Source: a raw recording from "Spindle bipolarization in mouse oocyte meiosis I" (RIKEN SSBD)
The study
The authors film mouse oocytes, which build spindles without centrosomes, and test what kinetochores and the microtubule crosslinker Prc1 do in spindle formation in meiosis I and II. Ndc80 is part of the kinetochore's Ndc80 complex.

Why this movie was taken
It is one recording from a collection that also has Ndc80f/f controls, other Ndc80-deleted oocytes, deleted oocytes expressing full-length Ndc80, and fused oocytes. This is an Ndc80f/f Zp3-Cre oocyte: Zp3-Cre deletes Ndc80 in the oocyte. Left: confocal fluorescence, EGFP-Map4 (microtubules, green) and H2B-mCherry (chromosomes, magenta), a maximum projection of 11 planes 4 µm apart, so depth is lost and objects at different heights overlap. Right: transmitted light, middle plane only. Field 53 µm, 0.119 µm per pixel; 150 frames about 5.03 min apart, 0 to 748.9 min. No treatment during filming is stated; the stage at the first frame is not recorded. Contrast is fixed for this movie alone, images are smoothed (gamma 0.8), bleaching is uncorrected, 32 missing frames are black, and whole-field jumps are probably re-centring. It was not chosen for what it shows.

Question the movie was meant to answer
How do microtubules and chromosomes become arranged over time in an oocyte lacking Ndc80, and what shape does any spindle take?

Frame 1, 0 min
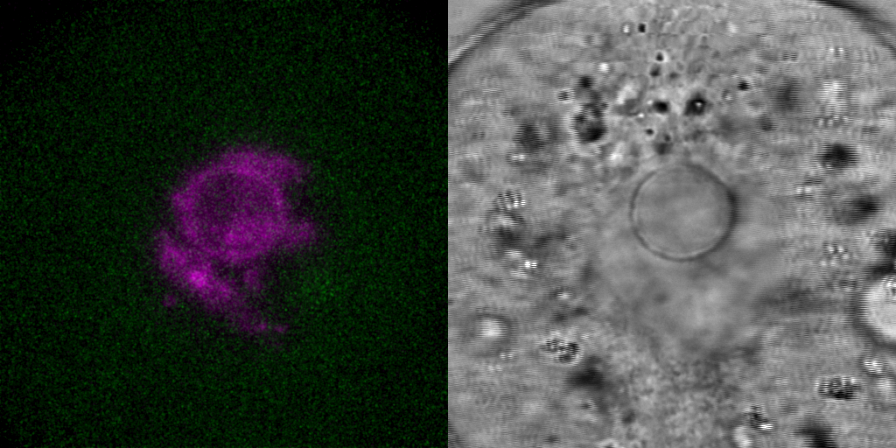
This mouse oocyte is still in, or just leaving, prophase I arrest: its germinal vesicle holds condensing chromatin and a spindle has yet to form. In transmitted light a smooth sphere about 12 µm across, the nucleolus, sits in a granule-free zone that is probably the nucleoplasm. I cannot trace a sharp nuclear envelope, so breakdown may be near or starting. H2B-mCherry shows chromatin wrapped around the nucleolus and extending into strands beside it, with one brighter clump, perhaps clustered heterochromatin. Individual bivalents are not resolved. EGFP-Map4 is almost uniformly dim, with at most a faint patch beside the chromatin, possibly a microtubule-organizing centre, so no dense microtubule array exists yet.

Normally, after envelope breakdown, acentriolar organizing centres and chromatin-driven nucleation produce a microtubule ball, which motors and crosslinkers elongate into a bipolar, barrel-shaped spindle. Kinetochores bind microtubule ends through the Ndc80 complex, aligning bivalents, and the study tests whether they also help the spindle become bipolar, alongside Prc1. Here Zp3-Cre deleted Ndc80 during oocyte growth, so the oocyte should enter meiosis without it. The test begins once microtubules meet chromosomes: will two poles form, in what shape, and will the chromosomes gather between them?

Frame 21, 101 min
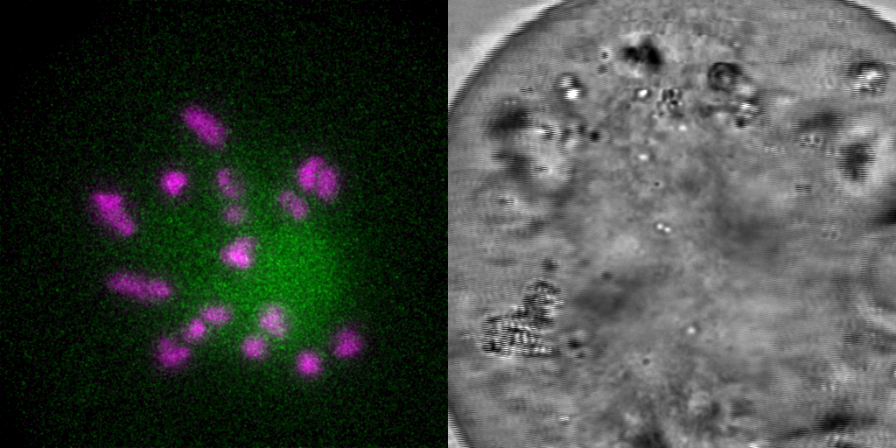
The oocyte has left prophase arrest and built a microtubule mass among its chromosomes, but no bipolar spindle yet. EGFP-Map4 brightened beside the still-wrapped nucleolus from 5 min and in a separate cytoplasmic patch by 15 min, supporting the earlier guess of organizing centres. Between 20 and 25 min the nucleolus disappeared and the H2B-mCherry shell around it collapsed into a clump, so the envelope probably broke down then. By 40 to 50 min compact chromosomes were spreading from the clump, with microtubules among some of them. Rising Cdk1 activity probably drove both condensation and nucleation.

By 75 to 101 min the clump has dispersed into separate bodies, probably mostly bivalents, spread over about 33 µm around and across a diffuse, rounded microtubule mass with no distinct poles. In normal oocytes, chromosomes also move outward on a microtubule ball, helped by chromokinesins, before forming a belt. In an Ndc80f/f control and an Ndc80-rescued oocyte filmed the same way, however, they spread only about half as far at this stage. The scatter here is therefore probably already a defect: outward transport proceeds, but without Ndc80 the chromosomes are poorly held in.

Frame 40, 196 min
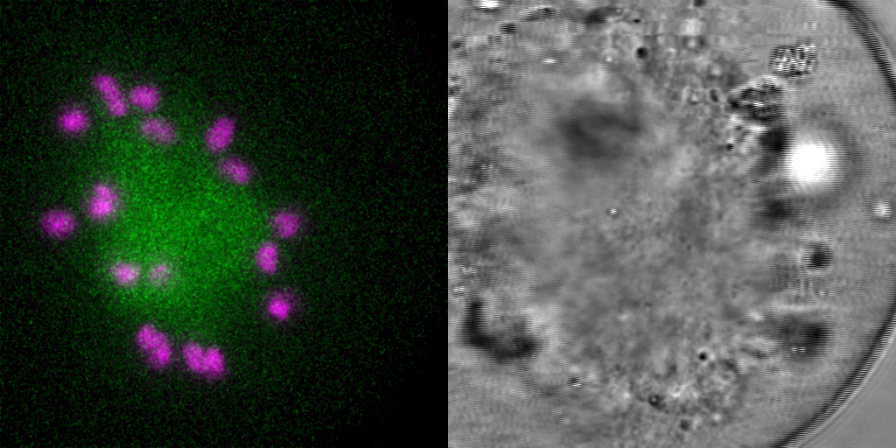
The microtubule mass is growing into a broad ball, but the oocyte has neither separated two poles nor gathered its chromosomes into a plate, roughly 2.5 to 3 hours after probable envelope breakdown. EGFP-Map4, offset to one side of the chromosomes until about 131 min, lies more centrally among them from 151 min and by 196 min fills a wide, slightly elongated area without focused ends. Most H2B-mCherry bodies move gradually to its margin, leaving only a few overlying it, while the chromosome field still spans about 35 µm.

Outward transport along microtubules, probably by chromokinesins, would explain this clearing without Ndc80-dependent end-on attachment. Lacking that attachment, chromosomes may be poorly held in toward the microtubules. The loose ring could also be a prometaphase belt seen end-on, since the projection hides depth, but its breadth and irregularity make scatter over a ball more likely. Normal spindles also pass through a ball stage, so failed bipolarization is not yet established.

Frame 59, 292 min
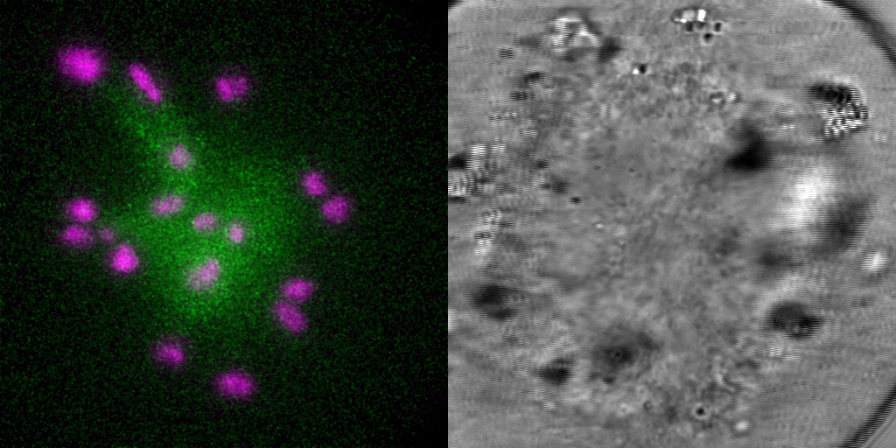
The oocyte has turned its microtubule ball into an irregular mass with one tapering arm, still without two opposed poles or an aligned plate, roughly 4 to 4.5 hours after probable envelope breakdown. One side of the EGFP-Map4 mass protrudes by 211 to 226 min. It narrows by 261 min and by 292 min reaches an H2B-mCherry body elongated along the arm's axis. Microtubules can therefore still be drawn into an elongated array, probably by motors and crosslinkers, but the opposite side stays broad and unfocused. The elongated body may be a bivalent aligned with or pulled along the arm.

The chromosomes have spread further, to about 42 µm, some lying beyond the visible microtubules, as expected if weak attachment fails to hold them in. Others, about five, overlie the mass, so the earlier clearing to its margin did not last, although depth or rotation could contribute. Bipolarization now looks delayed or defective, but slow maturation remains possible.

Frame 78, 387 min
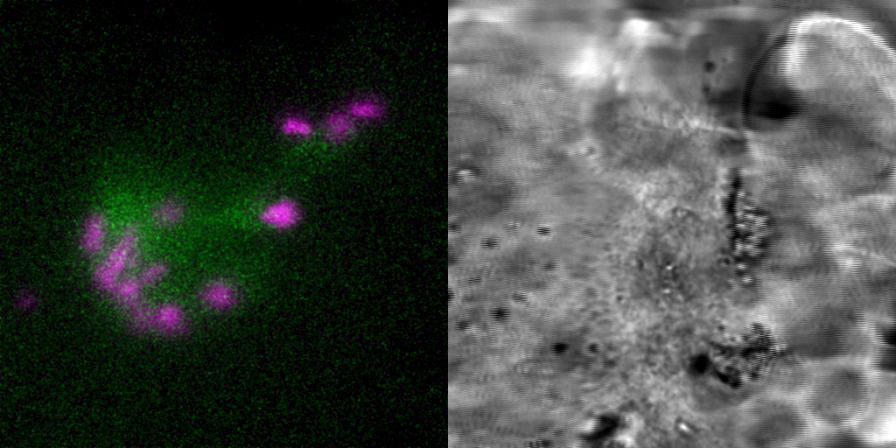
The oocyte fails to turn its microtubule mass into two opposed poles, and then the array dwindles while its surface and chromosome field change abruptly. The single arm persists to about 342 min. By 352 to 357 min EGFP-Map4 fans out from one corner along two edges, so the microtubules form several uneven extensions rather than one axis, making slow maturation into a normal bipolar spindle less likely. Motors can probably still bundle microtubules here, but kinetochores lacking Ndc80 probably cannot recruit the crosslinker Prc1, which promotes Kif11-driven bipolarization in mouse oocytes, a role that does not need stable microtubule attachment (PMC12214816).

From 362 min the total EGFP-Map4 signal falls, to about half by 387 min, as expected if Cdk1 activity drops at anaphase onset. Over the same time many H2B-mCherry bodies gather in an arc along one side, while one bright body and a group of three lie some 15 to 30 µm away, faintly linked by microtubules. Transmitted light shows a flattened margin at 372 min and bulging, folded outlines by 387 min. This is probably disordered anaphase with attempted cytokinesis, since Ndc80 loss can weaken the spindle checkpoint, although rotation or a shifted focal plane could contribute.

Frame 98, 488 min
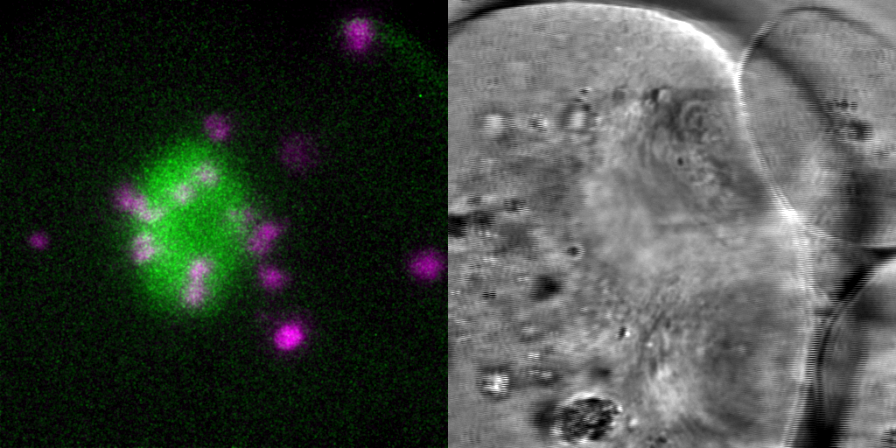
The oocyte has probably completed a disordered anaphase I, cast off chromosomes and begun building a meiosis II microtubule array. At 397 to 407 min the chromosomes clump, while EGFP-Map4 forms a bent band tapering to a constriction, with a second strand continuing to chromosomes beyond. This resembles a central spindle pinched by cytokinesis. From 407 min a boundary separates the oocyte from rounded bodies that overlap one or two H2B-mCherry bodies and faint microtubules, probably polar-body material. This favours the earlier anaphase reading over simple rotation.

Microtubules reassemble around the retained clump from about 412 min, fastest between 422 and 432 min, and level off near 437 min. Cdk1 activity, which in mouse oocytes falls at anaphase I and rises again for meiosis II (PMC12214816), probably drives this. By 472 to 488 min they form a dense oval of about 15 by 21 µm without focused poles. The clump has again dispersed over and around it, with some chromosomes lying outside but apparently still within the oocyte. Repeated scatter suggests that alignment still fails without Ndc80, though an early meiosis II spindle may yet acquire poles.

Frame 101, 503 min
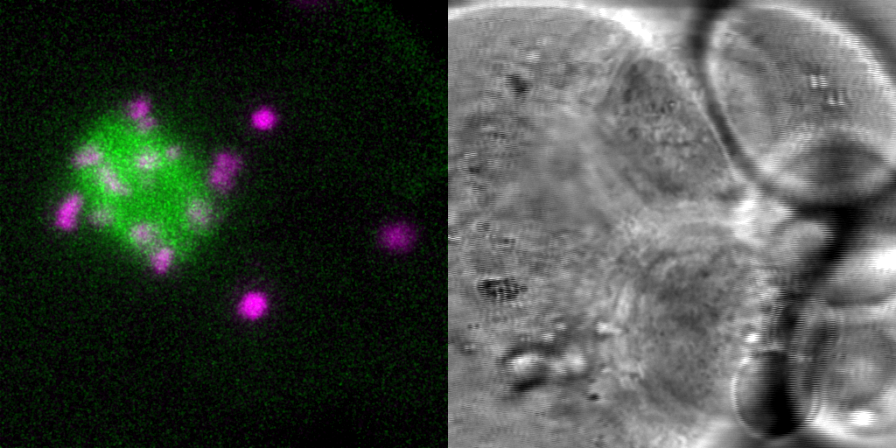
The oocyte reshapes its probable meiosis II microtubule array without separating two poles. EGFP-Map4 shows the dense oval, about 15 by 21 µm at 488 min, shorten until it is almost round, about 18 µm across, at 498 min. By 503 min it is drawn out again, to about 15 by 20 µm, on an axis tilted by some 45°, with an angular outline and broad, unfocused ends. Losing one axis and taking up another suggests that sliding microtubules have not yet fixed a pole-to-pole direction, although an oval tipping out of the viewing plane and back could look similar.

Chromosomes near the array shift around its surface, and by 498 min one elongated body lies along its margin. They can probably still contact microtubules laterally or through their arms, but do not converge on a plate.

The two brightest outlying H2B-mCherry bodies barely move relative to each other once whole-field drift is allowed for, and no microtubules are visible at them, so they are probably uncaptured. The upper one now overlaps a sharply bounded, lens-shaped zone in transmitted light, so the earlier placement of outlying chromosomes within the oocyte is uncertain: some may sit in overlapping polar-body-like lobes.

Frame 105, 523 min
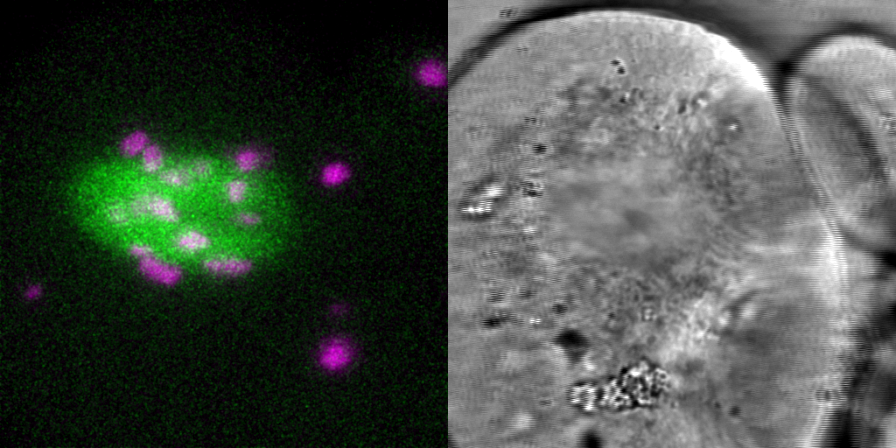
The oocyte is stretching its probable meiosis II microtubule array along one main axis, the first hint here of two opposed ends. EGFP-Map4 lengthens from about 20 to 26 µm while the width stays near 14 µm. Most of this happens by 518 min, when the mass also turns from oblique and angular to a smooth ellipse. Motors and crosslinkers are probably sliding microtubules apart without Ndc80, although a tilted array rotating into view could add apparent length. The ends remain broad, so focused poles are not established.

H2B-mCherry chromosomes leave both ends largely clear but occupy a wide middle zone rather than a plate; some lie lengthwise along its lower edge, consistent with lateral contact.

The two bright outliers keep nearly the same spacing and still lack visible microtubules, supporting non-capture. The field and probably the focal plane shifted, so the lost lobe outlines and newly visible outlying bodies need not mean that membranes or chromosomes changed.

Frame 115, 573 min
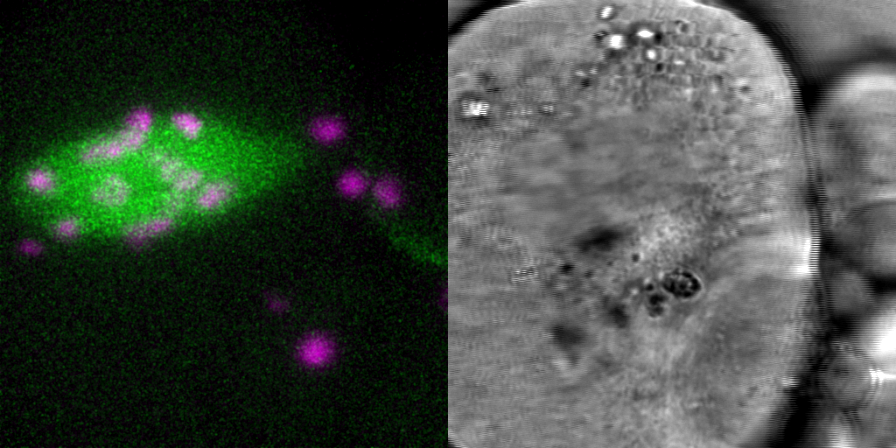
The oocyte keeps stretching its probable meiosis II array into a bipolar-like spindle, in two steps rather than steadily. EGFP-Map4 lengthens from about 27 to 30 µm by 538 min, holds there to 558 min, then reaches about 34 µm by 568 min, while its width stays near 13 to 15 µm. By 573 min one end tapers and the other remains blunt. Outward sliding by motors and crosslinkers probably contributes, but the second step coincides with a turn of about 15°, so tilting into the viewing plane may add to it. Bipolar shape can therefore emerge without Ndc80, as expected if kinetochore-independent pathways support meiosis II spindles (PMC12214816). Alignment does not: H2B-mCherry chromosomes scatter along the spindle, one near the blunt end. Two stand off one side to 558 min and lie closer or against it by 568 to 573 min. Another slips from the tapering half to beyond its end, suggesting unstable attachment, although spindle rotation could mimic these moves.

A more distant chromosome has faint microtubules at 538 to 548 min, and a 573 min microtubule streak lies outside the oocyte margin, probably in a polar body. The two bright outliers overlap polar-body-like lobes, so my earlier non-capture reading is weaker: membranes may separate them from the spindle.

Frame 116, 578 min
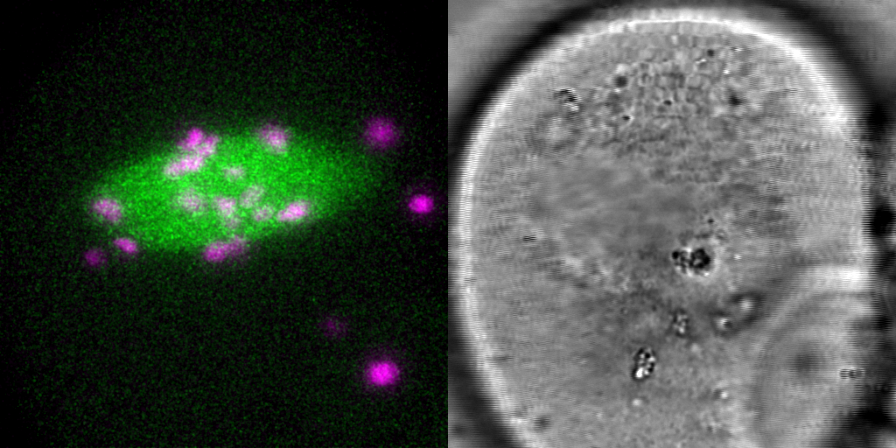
The oocyte keeps its bipolar-like array without extending it further: EGFP-Map4 still marks a spindle about 35 µm long and 13 to 14 µm wide. The elongation that peaked by 573 min therefore pauses here, probably because outward sliding is balanced, although five minutes cannot show a lasting plateau. One end still tapers more than the other. In transmitted light, a smooth zone now coincides with the array, consistent with the spindle excluding organelles.

Chromosomes remain scattered. Once whole-field drift is allowed for, two H2B-mCherry bodies along the tapering half sit about 2 µm nearer that end, away from mid-spindle. Motor transport or lateral sliding could do this without Ndc80, but so could a slight roll. Several central bodies now look separate, probably because they are in sharper focus rather than because they divided.

The lower bright outlier and a fainter neighbour overlie a rounded polar-body-like lobe. The upper one lies just inside the oocyte's mid-plane outline, so my assigning both bright outliers to lobes was too firm.

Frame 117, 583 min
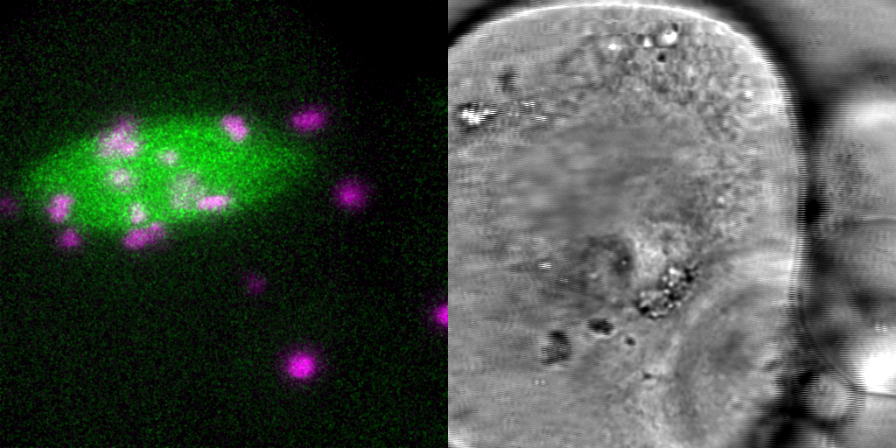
The oocyte holds its bipolar-like spindle steady: EGFP-Map4 still marks an array about 35 µm long and 14 µm wide, with one tapering end, so the pause in elongation continues. Outward sliding and opposing forces are probably close to balance without Ndc80.

Its chromosomes still form no plate. Once the field shift is allowed for, one H2B-mCherry body on the spindle's edge sits about 3 µm nearer the tapering end, while a body near the blunt end sits about 2 µm nearer mid-spindle. Most others keep their places. Such uncoordinated moves fit lateral transport or unstable attachments, though a slight roll or depth change could mimic them.

The shifted field brings in rounded lobes beyond the oocyte margin, with a bright chromosome overlying them, supporting chromosome loss into polar-body material. The upper bright outlier now overlaps the mid-plane margin itself, so my placing it just inside the oocyte was too firm.

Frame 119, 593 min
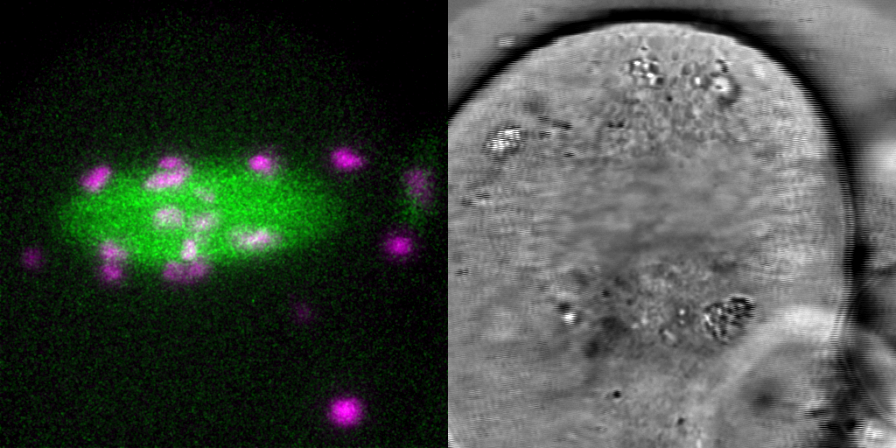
The oocyte keeps its spindle at about 34 µm long and 13 µm wide while its chromosomes still change position, so elongation has stalled without alignment following. EGFP-Map4 shows the array turning by only a few degrees, and its two ends now look more alike; the earlier one-sided taper may partly have been tilt.

The clearest move is in the cluster on the spindle's upper flank. One H2B-mCherry body separates by 588 min and by 593 min lies roughly 6 µm nearer the blunt end, while its neighbours stay near mid-spindle. Because neighbours do not follow, rotation alone is unlikely. A motor, perhaps dynein or a kinesin acting through lateral contacts, could carry it without Ndc80, with no stable opposing attachment to hold it back.

Just beyond the oocyte margin, another chromosome overlaps faint microtubules, strengthening the view that polar-body material received both. One bright outlier still overlaps the margin, leaving its compartment unresolved.

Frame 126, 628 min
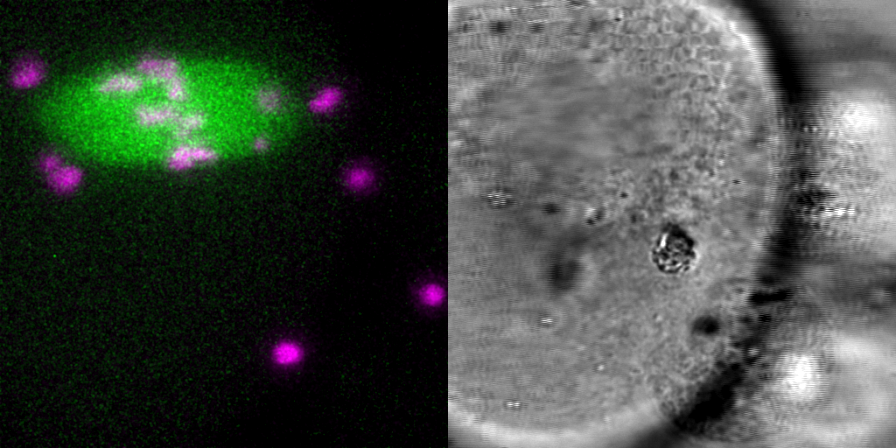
The oocyte now partly gathers its chromosomes across the middle of its bipolar-like spindle, though not into a true plate. H2B-mCherry bodies overlying the spindle were spread over much of its length. By 603 min they are nearer the middle, and by 623 min many form a loose band about 6 to 8 µm deep, which is less even at 628 min. Chromokinesins or CENP-E could push chromosomes toward mid-spindle along laterally contacted microtubules without Ndc80. A slight roll may also contribute to the apparent gathering, so my emphasis on failed convergence was too strong.

Alignment stays incomplete. The chromosome that had moved toward the blunt end lies beyond it by 603 min and does not return, one remains in the opposite half, and others sit off the ends or flank. Without stable end-on attachment, chromosomes near the ends are probably not brought back reliably.

EGFP-Map4 shows the spindle at about 32 µm long, at most slightly shorter, with no anaphase separation.

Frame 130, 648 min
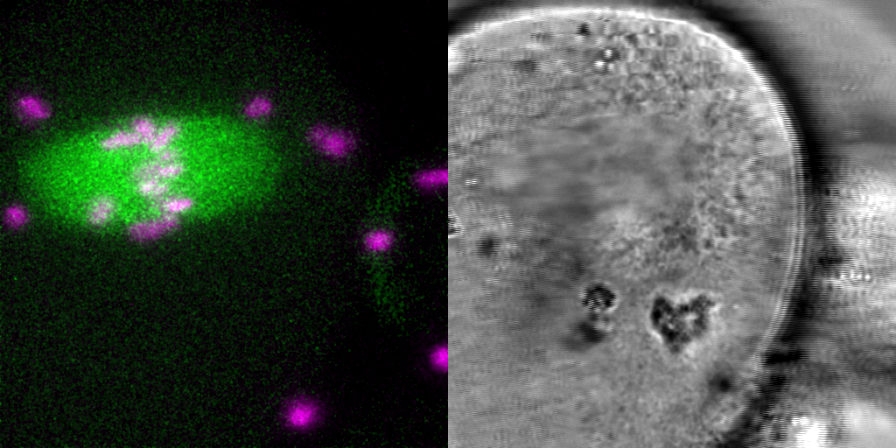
The oocyte draws more chromosomes to mid-spindle, tightening the loose band while the spindle stays about 30 µm long and shows no anaphase. One H2B-mCherry body at the band's edge drifts to about 9 µm from it by 638 min, then returns by 648 min. An outlier near the same end lies off the flank until 643 min, then overlaps EGFP-Map4 and ends about 6 µm closer to mid-spindle. Chromokinesins or CENP-E could push such chromosomes inward through lateral contacts without Ndc80. A roll could make the outlier seem to enter the spindle, but explains movement along its axis less well.

The opposite half behaves differently: one of its chromosomes now lies off the flank near the end, and others remain outside, so alignment is still partial. My earlier suggestion that near-end chromosomes are not brought back reliably holds for some, not all.

Outside the oocyte, a microtubule patch shifts toward the margin and now overlaps a chromosome there, probably through polar-body rotation or microtubule remodelling.

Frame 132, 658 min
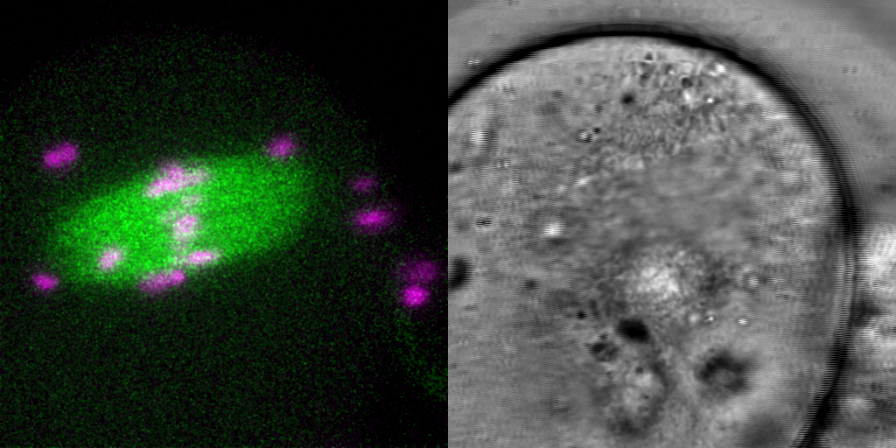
The oocyte keeps its bipolar-like spindle while its loose chromosome band skews, so the gathering at mid-spindle is not yet stable. EGFP-Map4 still marks an array about 31 to 33 µm long and 14 µm wide, turned by about 10°, with no anaphase separation.

The band does not turn with it. Relative to the spindle axis, two H2B-mCherry bodies on the lower flank sit about 4 µm nearer one end, whereas the upper cluster stays near the middle and looks more compact. The two keep their mutual spacing, so they may be dragged together by sliding microtubules, or the spindle may have swung past weakly held chromosomes. Tilt in the projection could exaggerate the skew. Without Ndc80, lateral contacts probably do not fix a common plane.

The outlier that had just entered the spindle is already moving back out: it still overlies microtubules but now lies about 9 µm from mid-spindle instead of 6 µm. Its inward move therefore did not end in a stable position. Several other bodies off the ends and flanks remain unincorporated. The bodies near the oocyte margin cannot be matched confidently, because focus has probably shifted, so their compartment stays unresolved.

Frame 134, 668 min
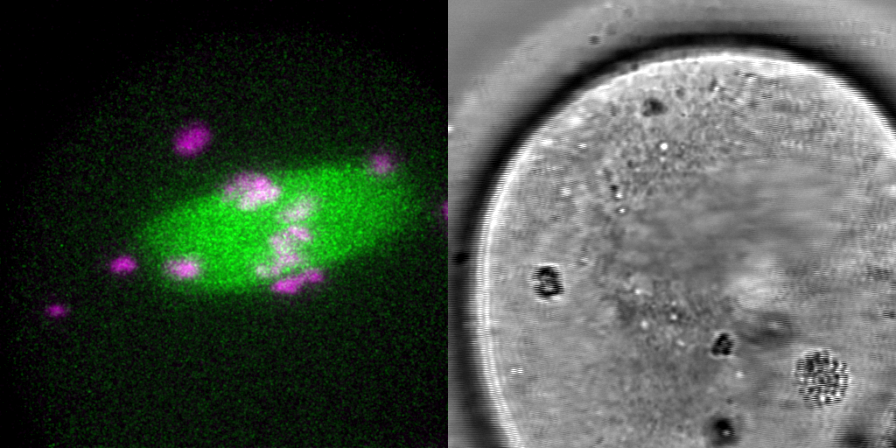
The oocyte keeps its bipolar-like spindle while chromosomes continue to shift along it. EGFP-Map4 still marks an array about 32 µm long, turned by only a few degrees, with no anaphase separation.

The two H2B-mCherry bodies on the lower flank move back across mid-spindle, about 4 µm along the axis by 668 min. The upper cluster sits about 2 to 3 µm nearer the opposite end. The band therefore reverses its lean rather than flattening into a plate, so the earlier skew was transient. Opposing motor forces through lateral contacts could produce such wandering without Ndc80, although a modest spindle tilt could contribute.

The outlier that entered the spindle by 648 min has now slid back to about 11 µm from its middle, undoing most of its inward move, and another chromosome lies just beyond that end. Transport toward mid-spindle is thus reversible here, as expected if no stable end-on attachment captures an arriving chromosome. An outlier off the upper flank shifts about 5 µm relative to the spindle by 668 min without joining it; it shows no visible microtubule link, so passive drift or rotation is likely.

